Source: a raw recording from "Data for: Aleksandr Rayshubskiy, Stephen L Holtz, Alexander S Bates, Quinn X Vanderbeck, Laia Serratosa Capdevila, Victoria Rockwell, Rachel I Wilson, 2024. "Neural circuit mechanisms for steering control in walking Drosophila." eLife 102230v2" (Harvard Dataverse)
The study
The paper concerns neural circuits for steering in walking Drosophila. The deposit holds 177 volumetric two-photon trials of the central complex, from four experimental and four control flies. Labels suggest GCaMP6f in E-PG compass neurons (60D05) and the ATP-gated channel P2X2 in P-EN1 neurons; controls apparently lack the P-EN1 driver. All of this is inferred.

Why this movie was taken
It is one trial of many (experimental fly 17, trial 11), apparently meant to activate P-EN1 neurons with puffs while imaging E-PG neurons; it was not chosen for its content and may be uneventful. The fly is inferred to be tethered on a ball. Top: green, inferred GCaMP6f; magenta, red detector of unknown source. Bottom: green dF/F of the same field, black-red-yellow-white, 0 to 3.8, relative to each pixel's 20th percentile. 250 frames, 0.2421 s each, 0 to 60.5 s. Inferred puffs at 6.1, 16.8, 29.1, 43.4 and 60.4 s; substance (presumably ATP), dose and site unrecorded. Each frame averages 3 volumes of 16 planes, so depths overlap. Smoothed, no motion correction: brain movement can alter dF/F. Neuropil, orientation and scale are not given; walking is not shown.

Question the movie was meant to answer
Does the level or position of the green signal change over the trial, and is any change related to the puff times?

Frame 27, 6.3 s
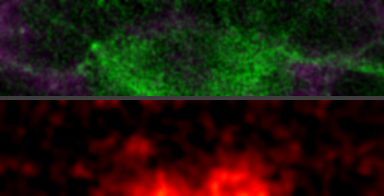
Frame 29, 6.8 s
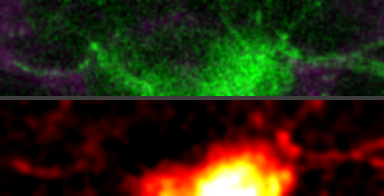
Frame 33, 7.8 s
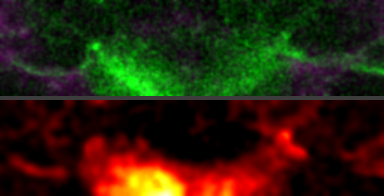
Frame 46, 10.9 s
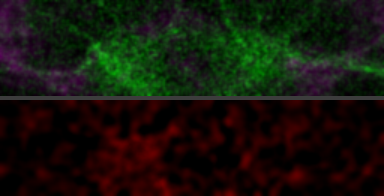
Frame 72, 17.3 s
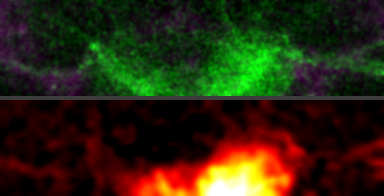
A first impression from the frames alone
E-PG activity surges at one low ring site after all four testable puffs. The frames show calcium gathering low on the opposite flank at 6.8, 17.3, 29.4 to 30.1 and 44.2 to 44.7 s, at or beyond the top of the dF/F scale. Spontaneous bouts of this trial (1.7, 34.5, 53.5 s) lie elsewhere and are weaker. In other work, P-EN stimulation excites E-PG neurons and can set bump position. Inference: local P-EN1 drive imposes a position and adds gain. A puff-evoked turn is not excluded, and the notes report similar surges unrelated to puffs in one control trial.

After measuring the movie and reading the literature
Each puff sends compass activity to one spot
After all four testable puffs in this recording, compass-neuron activity flares within a second at the same place on the ring, an effect the source paper already reports and used when timing its stimuli.

Not tested, first: what causes the effect. Pipette position, ATP, genotype and walking are absent from these files; random puff timing and other fly 17 trials were unavailable, and only one control fly was opened.

Compass (E-PG) neurons carry a bump of activity around a ring. Here it wanders over the left and upper ring, then after 4 of 4 testable puffs it vanishes there and flares low on the right. The low-right dF/F reaches 3.3-3.55 within a second and never passes 0.46 outside post-puff windows. Landing angles are 337, 316, 311 and 305 degrees. The bump then leaves, leftwards after puff 1 and up the right flank afterwards. The observation is correct.

Processing could not have produced the timing: the red channel shifts by at most 0.5 pixel, without a step at puffs, and raw green rises too. It does affect size and angle: the ring is cropped at the bottom, depths are averaged, and a dim baseline inflates dF/F.

It repeats in 3 of 3 other experimental movies (two flies) and not clearly in 2 control movies. Because puffs were hand-timed to the bump, I compared each with non-puff moments of similar bump position: 16 of 16 experimental and 0 of 13 control puffs beat all of them, under nine settings. The low-ring peak exceeds the non-puff maximum in 14 of 16 against 0 of 13. Measurements against me: 2 of 16 experimental puffs landed more than 45 degrees away; weak control activity lay near the same site after 7 of 13 puffs; control trial 18 is borderline (p = 0.064); fly 23 and control trial 5 move more.

The simplest cause, inferred and backed by the paper's pipette site and driverless controls, is local P-EN1 drive of E-PG neurons. A puff-evoked turn is not excluded. Added gain is not established: total dF/F exceeds the non-puff maximum in 13 of 16 puffs, but raw ring signal in only 6 of 16, four of them in this movie.

The source paper (PMC12279373) already says this: within an experiment the bump tended to jump to the same location in every trial, and injections were timed to exploit it. Results and Figure 4 describe the jump, its rarity in controls and its return, crediting Green et al. 2019, which I could not open. What remains is one movie's unusually strong surge, of unknown cause. Low interest as a discovery.

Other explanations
1. Puff-evoked turn or startle carries the bump (about 5 %). For: walking not shown; control trial 18 has small, later low-ring rises (1.0-1.7 s) after four of six puffs, p = 0.064, and lies near the same site after 5 of 6. Against: control trial 5 is unlocked (p 0.536) and 0 of 13 control puffs beat matched moments. Not excluded by images. 2. Experimenter timing makes natural returns look evoked (about 2 % as whole cause). For: manual timing documented; pre-puff angles clustered, 0.93; a bout starts about 1 s before both fly 23 puffs. Against: 16 of 16 puffs beat every matched non-puff moment. 3. Movement, dye or display artefact (about 1 %). Against: shift at most 0.5 px here, no whole-field red step, raw green rises. Fly 23 and control trial 5 do move (up to 6.8 and 3.7 px), so they are weaker evidence. 4. Ring cropped at the bottom, depths averaged, per-pixel baseline: cannot create the puff-locking but bias angles toward the bottom, merge depths and inflate dF/F; a contributor.

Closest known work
Nearest opened: PMC12279373, the same experiment and result, including one landing location per experiment. What is left as new: only the unusually large total activity in this one movie, and rough similarity of the site across 3 flies, both unquantified in the passages read. PMC5440168 (opened at keyword passages): optogenetic P-EN activation while imaging E-PG neurons in dissected brain; whole population, no imposed bump position. PMC10881397 (opened at keyword passages): ATP/P2X2 in the bridge, but in PFL2 cells, with steering read-out. Green et al. 2019, cited by the source as the method and earlier bump-jump result, could not be opened under the id tried from memory; nor could a guessed id for Green et al. 2017.

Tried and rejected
Motion, saturation, duplicate frames, dye flash: rejected for this movie. Whole-field trace alone: misleading in fly 23, where a right-flank bout starts about 1 s before each puff; sector profiles separate the later low landing. General gain: 13 of 16 by dF/F but 6 of 16 by raw signal, so not accepted. Fixed direction of departure: rejected, since the bump leaves leftwards after puff 1 but up the right flank after puffs 2-4. Return to the pre-puff position within 6 s: 11 of 16 experimental but 10 of 13 control puffs by a loose criterion, so uninformative.

